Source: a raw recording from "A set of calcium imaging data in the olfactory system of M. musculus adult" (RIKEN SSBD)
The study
In vivo two-photon GCaMP imaging of sensory neuron cell bodies, their axon terminals in glomeruli, and mitral/tufted cells, comparing activity during different nasal airflows and during odors at several dilutions.

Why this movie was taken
It is one recording of that collection, in olfactory bulb mitral/tufted cells (dendrites in glomeruli, inferred), GCaMP variant not recorded. The odor is benzaldehyde 1:100000, with one artificial sniff per 0.6 s (both inferred from labels, the sniffs also from the series' signals). Odor onset, first of six presentations, is put at about 48 s from sampled trials of the series; no stimulus or breathing trace exists. Both panels show the same 509 x 24 µm strip, 0.66 µm per pixel. Top: gray fluorescence, fixed contrast. Bottom: dF/F against the 41-46 s mean, 4 µm blur; black no change, red +30%, yellow +80%, white +150% or more, blue -25%, cyan -50%. The 188 frames, 0.106 s apart, each average 3 scans and cover 41.0-60.8 s of 315 s. Motion, bleaching and detector offset are uncorrected.

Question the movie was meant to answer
Does fluorescence change around the inferred odor onset, where in the strip, and does any change relate to the sniff cycle?

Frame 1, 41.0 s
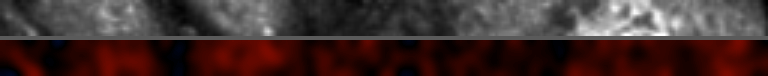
Before odor, mitral/tufted dendrites in several glomeruli probably hold slightly more calcium than their own baseline average, as expected if the bulb is already active during odorless artificial sniffs. GCaMP fluorescence fills textured patches roughly 50-70 µm wide, a size that fits single glomeruli (median about 78 µm in adult mice, PMC12686850) cut by this narrow strip, with dimmer gaps between them. The brightest patch is a mesh around small dark voids, perhaps dendritic tufts surrounding unlabelled cell bodies or vessels; its brightness may reflect expression as much as calcium.

Each glomerulus normally collects axons from sensory neurons expressing one odorant receptor. Their glutamate, shaped by local interneurons, excites mitral/tufted tufts, and calcium enters through receptors and voltage-gated channels. Rhythmic airflow without odor is thought to entrain sensory neurons, partly through mechanosensation (PMC7378796), so sniffing can impose a rhythm by itself. The experiment asks whether dilute benzaldehyde adds to, suppresses or retimes that activity.

Now dF/F is modestly raised, by about 5-10%, in two neighboring patches, the mesh and the far end of the strip, while the gaps stay nearer zero. That patchiness favors glomerular activity, but one frame cannot separate a sniff-driven rise from spontaneous firing, slow bleaching or tissue movement.

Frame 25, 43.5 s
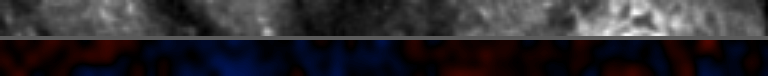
Mitral/tufted dendrites cycle their calcium up and down every 0.6 s before any odor, rather than holding a steady level. In the second glomerulus-sized patch, GCaMP fluorescence peaks at 41.5, 42.2, 42.8 and 43.3 s and dips at 41.3, 41.8, 42.5 and 43.1 s, and is falling through its mean again at 43.5 s. That is the inferred sniff period, so each odorless artificial sniff probably drives a brief wave of sensory input, followed by calcium clearance. In the continuous-airflow recording of what looks like the same strip, this 0.6 s rhythm is absent, so it depends on pulsed airflow.

The swing is largest in the second patch, from about +14% to -17% on average, and smaller in the brightest mesh, about +8% to -8%, so glomeruli may differ in airflow drive. Below-mean values are troughs of the cycle, not necessarily inhibition. The repeated recovery argues against bleaching as the cause. However, the gaps swing too, by about 5%, which weakens my earlier patchiness argument: scattered neuropil light or airflow-driven focus shifts could contribute.

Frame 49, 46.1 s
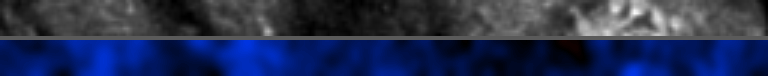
Before odor, the mitral/tufted dendrites keep cycling their calcium every 0.6 s, and glomeruli appear to differ slightly in timing as well as amplitude. In the second patch, GCaMP fluorescence peaks at 44.0, 44.6, 45.1 and 45.8 s, each time falling below its mean in between, and reaches about -13 to -16% in the first two glomerulus-sized patches at 46.1 s.

The glomerulus beside the bright mesh runs late, by roughly 50-80 ms over most of these cycles: it is still near its mean at 44.8 s when the second patch is about 8% low, and below its mean at 44.4 s when the second has just recovered. The first patch usually trails too, by less. Tufted and mitral cells are known to differ in inhalation-linked latency more than their sensory input does (PMC6597857), so local inhibition as well as receptor drive could set such delays. A uniform focus shift would not readily produce this stagger, but tissue tilt and noise could, and the gaps still swing. The 46.1 s trough precedes the inferred odor, so it needs no odor-evoked inhibition.

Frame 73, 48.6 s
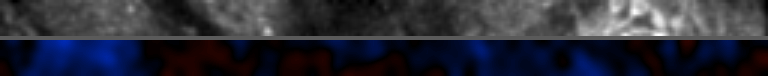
Sniff-locked cycling of dendritic calcium continues across the inferred odor onset near 48 s, with no separable odor response yet. In the second patch, GCaMP fluorescence peaks at 46.4, 46.9, 47.6 and 48.2 s with troughs between, and is back near its mean at 48.6 s. The 48.2 s rise, about 12% on average, follows the inferred onset but is no larger than earlier peaks. Weak receptor drive at this dilution, or odor still on its way, could explain that.

The first patch stays below its mean at 46.9 and 48.6 s while the second is raised or at its mean. It does trail slightly in several cycles, but its average level has also sunk by about 5% since 44 s, so its sign alone overstates the delay.

The mesh's edge, along the dark void, brightens on each cycle about 0.1 s after the second patch, at 46.5, 47.0 and 47.7 s, which is why it stands out beside tissue already below its mean. Sideways tissue movement is too small to account for this, but axial movement or a later-driven tuft could.

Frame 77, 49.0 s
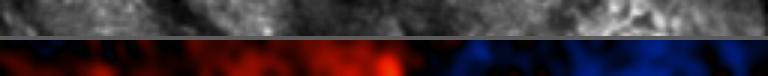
Odor-evoked calcium may be starting in the dim zone beyond the second glomerulus-sized patch, but it is only one frame old. At 49.0 s GCaMP fluorescence is about 9% up in the second patch and 13% up in this zone, with a small focus there near +30%, while the mesh and its neighbors fall below their mean. If real, mitral/tufted dendrites here are probably receiving stronger receptor input about 1 s after the inferred onset. The dim baseline inflates dF/F, and tissue tilt could produce opposite signs along the strip.

Just before, most areas rose at 48.7-48.8 s, the first patch a frame later than the second, and all slipped to or slightly below their mean at 48.9 s. That drop fits the normal falling phase of the 0.6 s cycle. The mesh and its edge carry on into their usual trough at 49.0 s, whereas the first two patches and dim zone turn upward about 0.3 s after their last peak, too early for the next sniff-cycle rise. This early reversal is the best sign that a new input has begun.

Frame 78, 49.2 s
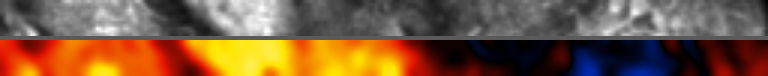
Mitral/tufted dendrites at one end of the strip are now strongly excited, very probably by benzaldehyde reaching the nose about 1 s after the inferred onset. Within one frame, about 0.1 s, GCaMP dF/F climbs from about 9% to roughly 80% in the second patch and to about half that in the dim zone beyond, with spots there near +85%, well above the earlier swings of about 15%. This supports the tentative start at 49.0 s. Synchronous receptor input probably opens glutamate receptors and voltage-gated calcium channels across many tufts at once.

The first patch goes from near its mean to only about +40%, so it is more weakly driven or starts slightly later; one frame cannot separate these. The dark gap before the second patch rises about 20%, which argues for separate glomeruli over a shared focus shift, although some light scatters into it.

The mesh averages about 5% below its mean, with spots near -15%, which is no deeper than its pre-odor troughs and so shows no inhibition yet. One rise cannot yet show sniff locking.

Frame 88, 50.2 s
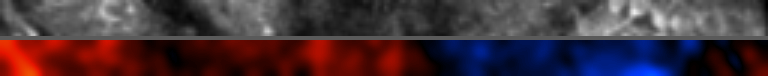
Benzaldehyde now drives mitral/tufted dendrites in two separate waves. In the second patch, GCaMP dF/F peaks near +110% at 49.3 s, falls to about +25% at 49.6-49.7 s, returns to roughly +100% at 49.9 s and drops to about +7% by 50.2 s. The waves lie 0.6 s apart, the sniff period, so calcium is largely cleared between bursts of receptor input and excitation hardly accumulates. However, the continuous-airflow counterpart also shows two smaller waves at the same times. A sniff pulse is therefore not needed to split the response; a pulsed odor supply could do it, with sniffs perhaps adding strength.

The first patch peaks lower, near +80%, and about 0.03 s later at half-rise. Tissue at the far end also joins weakly, averaging about +30% and then +15%.

Most of the mesh cycles shallowly around or below its mean, so weak drive explains it. Its edge does more: it stays at or below its mean, down to about -14%, and skips the brightening expected on each sniff. Lateral inhibition from the responding glomeruli is possible, and the edge also dims with odor in the counterpart.

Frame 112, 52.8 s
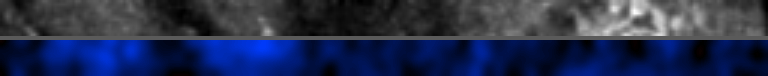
The benzaldehyde response has ended after two waves, and the second glomerulus now drops below its pre-odor level while its sniff rhythm continues. GCaMP fluorescence there is about 13% below its mean at 50.6 s, when a third wave would be near its peak, and reaches about -22% at 50.8 and 51.5 s, deeper than any pre-odor trough. Its next peaks, at 51.2, 51.8 and 52.3 s, only approach its mean. Averaged over whole cycles it sits about 11% low, against 2-3% for the mesh and the glomerulus beside it, so bleaching or a shared focus shift fits poorly. After-suppression is likely, perhaps from periglomerular inhibition or an after-hyperpolarization following strong firing.

The first patch falls later, still about 4% up at 50.6 s, and its later dip is shallower. Odor offset, receptor adaptation or local inhibition could end the drive, and without a stimulus trace I cannot choose.

The mesh's edge, dimmed during the odor, rebounds to its highest peaks so far, about +20% at 50.6 and 51.3 s. Release from inhibition could do this, though axial movement is not excluded.

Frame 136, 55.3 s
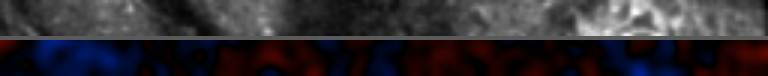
The second glomerulus recovers from its after-suppression, and the mitral/tufted dendrites settle back into sniff-locked cycling with no further odor response. GCaMP fluorescence there peaks at 53.0, 53.6, 54.2 and 54.8 s, from about 2% below its mean to about 3% above, with troughs still near -21% at 53.3 s but -15 to -17% afterwards. Its cycle average rises from about -11% to -5 or -6% by 54-55 s, so the suppression lasted roughly 3 s. The remainder is closer to the slow 2-4% decline of the rest of the strip, which bleaching could produce.

The rhythm keeps its pre-odor phase. The two odor waves peaked 0.05-0.1 s before the sniff peaks this rhythm predicts, less than one frame, so benzaldehyde did not clearly retime the activity.

The first patch shows no steady lag here: its rises range from about 40 ms before the second's to 85 ms after. The mesh's edge brightens on each cycle, about 0.1 s or less after the second patch, as at 54.8-54.9 s.

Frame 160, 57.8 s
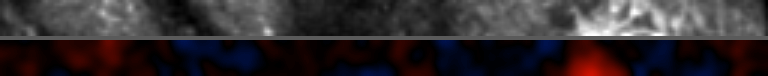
The mitral/tufted dendrites keep cycling their calcium with the sniffs and show no new odor response. In the second glomerulus, GCaMP fluorescence peaks at 55.4, 55.9, 56.6, 57.2 and 57.7 s and reaches troughs of about -14 to -17% at 55.6, 56.2, 56.9 and 57.4 s, within the pre-odor range. Its peaks remain a little lower than before odor, in step with the slow decline along the strip.

The first glomerulus's rises trail the second's by about 15-85 ms in these cycles, while its falls mostly coincide. The delay is therefore usually less than one frame; slower receptor drive or local inhibition could cause it.

The mesh's edge brightens to about 10-15% on average, over +20% in spots, at 56.0, 56.7, 57.2 and 57.8 s, again roughly 0.1 s after the second glomerulus. It thus follows the sniff on every one of these cycles: sniff-locked axial displacement or a late-firing tuft could each produce this.

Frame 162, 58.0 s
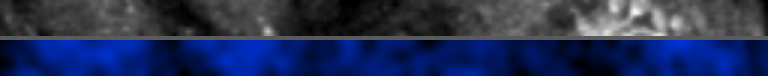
The mitral/tufted dendrites are completing another sniff cycle, with calcium falling together along most of the strip. GCaMP fluorescence in the first glomerulus goes from about +4% to roughly -15% within 0.2 s, while the second, already at or just below its mean, reaches a similar trough. The first falls about 0.05 s later this time. The trough comes 0.6 s after the one at 57.4 s, with recovery between, so it matches the inferred sniff period. Calcium clearance between bursts of receptor input probably contributes, but the dim gaps fall too, so scattered neuropil light or small focus shifts may add to the drop.

The mesh's edge falls last: it is still about 7% up when almost everything else is below its mean, then returns to or just below its mean. Neighboring voids hardly shift sideways, by well under 1 µm, so lateral displacement is a poor explanation; a late-firing tuft or axial displacement remains. Nothing here exceeds the pre-odor range.

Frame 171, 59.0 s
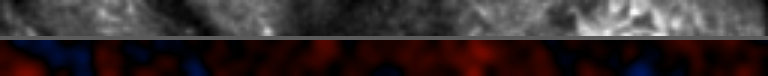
The mitral/tufted dendrites pass through another full sniff cycle. GCaMP fluorescence climbs out of the 58.0 s trough, reaches about 4% above its mean in the second glomerulus at 58.4 s, falls to about -15% by 58.7 s, peaks again at 58.9 s and is near or mildly above its mean along much of the strip at 59.0 s. Successive troughs and rises lie about 0.6 s apart, which again supports the sniff-period rhythm.

The first glomerulus is still below its mean at 58.4 and 58.8 s, when the second is raised or nearly recovered. Its rises trail by about 80 and 30 ms, but its 58.4 s wave is also weak and never reaches its mean, so low amplitude explains part of this.

The two rises differ elsewhere. The mesh's edge brightens to about 10%, with spots near +18%, at 58.4-58.5 s, outlasting the second glomerulus, which is already falling. It barely brightens at 59.0 s, when the glomerulus beside the mesh rises instead. Variable input or small focus shifts could produce this. No odor response is evident.

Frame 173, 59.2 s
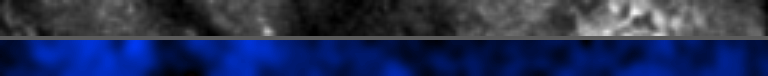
The mitral/tufted dendrites enter another sniff-cycle trough, as calcium is probably cleared between bursts of receptor input. GCaMP fluorescence goes from near its mean at 59.0 s to about 15-17% below it in the first two glomeruli by 59.2 s, roughly 0.6 s after the 58.7 s trough. The nearly dark gap between them falls only about 5%, so the change is largest in the dendritic tufts. The rest of the strip dips too, and since its structures hardly shift sideways, axial movement or scattered neuropil light remains possible.

The fall is not simultaneous. Both glomeruli are already 7-10% low at 59.1 s, while the one beside the mesh stays near its mean until the next frame. That again fits a slightly late glomerulus there. The first glomerulus falls at least as early as the second, so its lag is not constant from cycle to cycle.

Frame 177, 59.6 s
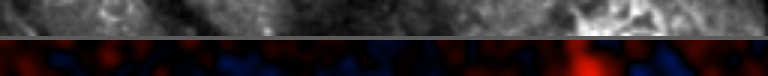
A new sniff cycle lifts calcium in the mitral/tufted dendrites, and this time the glomeruli clearly recover in sequence. Both of the first two glomeruli sit about 13-17% below their mean at 59.2-59.3 s. The second is back near its mean at 59.4 s and raised by about 6% at 59.5 s, while the first is still 10% and then 3% low; the first reaches its mean only at 59.6 s, as the second slips back to or slightly below its own. The delay is about 0.1 s, one of the longest between these two, and may lie mainly in the rise, as slower receptor drive or early local inhibition would predict. The dark gap between them rises with the second, so scattered light or focus shifts may still contribute.

The mesh's edge brightens last, to about 16% and over +25% in spots at 59.6 s, after the weak 59.0 s cycle. It follows the sniff in time but varies in strength; a tuft firing unevenly or slight axial displacement at this sharp border would both fit. No odor response is evident.

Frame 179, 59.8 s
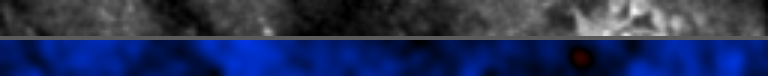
The mitral/tufted dendrites drop into another sniff-cycle trough, probably as calcium is cleared before the next burst of receptor input. GCaMP fluorescence goes from near its mean at 59.6 s to about 13-17% below it in the first two glomeruli and the far-end tissue by 59.8 s, 0.6 s after the 59.2 s trough and about as deep as before odor. The second glomerulus is already lower than the first at 59.7 s, so the first also falls slightly later this time, by about 0.07 s; my suggestion that its lag lies mainly in the rise may be too narrow.

The mesh's edge again falls last, staying about 13% up at 59.7 s and only reaching its mean at 59.8 s, much as it did around 58.0 s. Neighboring voids barely shift sideways, so this repeated late decay is not lateral displacement. A later-driven tuft fits, but axial movement remains possible, especially since dim tissue falls too.

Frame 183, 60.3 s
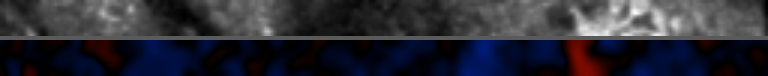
The mitral/tufted dendrites run through one more sniff-driven rise, with the second glomerulus again leading the first. GCaMP fluorescence in the second climbs from about 17% below its mean at 59.8 s to slightly above it at 60.1 s, peaks near +6% at 60.2 s and is back around its mean by 60.3 s. The first is still about 6% low at 60.1 s and only slightly raised at 60.2 s, a delay of about 0.05 s that slower receptor drive could cause. The peak comes about 0.6 s after the last and stays within the pre-odor range, so odor is not needed to explain it. The dim zone rises too, so scattered light or focus shifts may add.

The mesh's edge again peaks last, about 11% up at 60.3 s, one cycle after 59.6 s. The rise forms a band along the sharp border while the glomerulus beside it dips, a shape that suggests displacement. However, the sideways shift is only about 0.2 µm or less, enough for a change of about 1% there, so axial movement or a separately driven tuft fits better.

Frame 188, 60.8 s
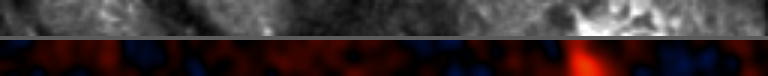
The mitral/tufted dendrites complete one more sniff cycle, and the mesh's edge brightens as strongly as it has at any time. GCaMP fluorescence falls together in the first two glomeruli at 60.4 s and reaches about -13% at 60.5 s, 0.6-0.7 s after the last trough. They then start to rise together, both about 4% low at 60.6 s; the second is above its mean at 60.7 s and the first at 60.8 s, so this cycle shows little lag.

The mesh's edge goes from about 5% below its mean at 60.6 s to about 22% above at 60.8 s, with spots near +40%, matching its 51.3 s peak. The signal fills a wedge inside the mesh while its border with the void barely moves, so a sniff-locked tuft or axial movement fits better than sideways displacement.

Across these frames, the clear odor effects are the brief two-wave response near 49-50 s, strongest in the first two glomeruli and dim zone, and the second glomerulus's suppression of roughly 3 s that followed, on a sniff-period rhythm present before and after.

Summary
In the olfactory bulb, receptor-neuron axons excite mitral/tufted dendrites within glomeruli, and calcium entering those dendrites brightens GCaMP. From 41 s, before odor, fluorescence already rises and falls along the strip every 0.6 s, the inferred artificial-sniff period, by about ±10% in the second patch and ±4-9% elsewhere. A continuous-airflow recording of what looks like the same strip lacks this rhythm, so pulsed airflow causes it. Mechanically driven sensory input is the likely route (PMC7378796), although axial movement or scattered neuropil light may add to it.

About 1 s after the inferred onset, activity rises in the first two glomerulus-sized patches and the dim zone beyond (49.0-49.2 s). The second patch peaks near +110% at 49.3 s, falls to about +25%, returns to roughly +100% at 49.9 s and is nearly back by 50.2 s. It then sits about 11% low until 53 s, with troughs near -22%, and recovers by 54-55 s. The first patch falls later. Sniff-period cycling continues throughout, to 60.8 s.

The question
The movie answers this mostly. Fluorescence clearly changes after the inferred onset: large rises at 49.2-49.9 s fill the first two patches and the dim zone, with a weaker rise at the far end. Most of the mesh stays within its pre-odor range, but its edge loses its usual sniff peaks and averages about 8% low during the odor. The baseline rhythm is tied to pulsed airflow. The two odor waves lie 0.6 s apart, close to the sniff phase, yet the continuous-airflow recording shows two smaller waves at the same times, so pulsed odor delivery could explain them and one wave per sniff is not shown. No breathing or stimulus trace exists, one presentation cannot prove that benzaldehyde caused the rise, and uncorrected axial movement affects the small swings most.

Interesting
1. The second glomerulus is suppressed for roughly 3 s after its response, far more than neighboring tissue. Periglomerular inhibition or an after-hyperpolarization could do this. Confidence in the dip is good for this trial; the cause is open, and no lasting dip is clear in the continuous-airflow trial, where the response was smaller. Repeated presentations and inhibitory blockers would test it.

2. The first glomerulus tends to trail the second, but typically by only 30-40 ms, up to about 0.1 s, and not in every cycle. Slower receptor drive could delay it, or bulb circuits, since mitral/tufted latencies vary more than sensory input explains (PMC6597857). Confidence is modest, because the lag is below the frame interval. Faster scans with an airflow trace, plus receptor-axon imaging, would test this.

3. The mesh's edge brightens about 0.1 s late on most sniffs, dims during the odor and rebounds to about +20% afterwards and again at 60.8 s. Sideways movement is too small to explain it; a separately driven, odor-inhibited tuft or axial movement could. Confidence in a neural origin is low to moderate; a calcium-insensitive second fluorophore and volume imaging would decide.

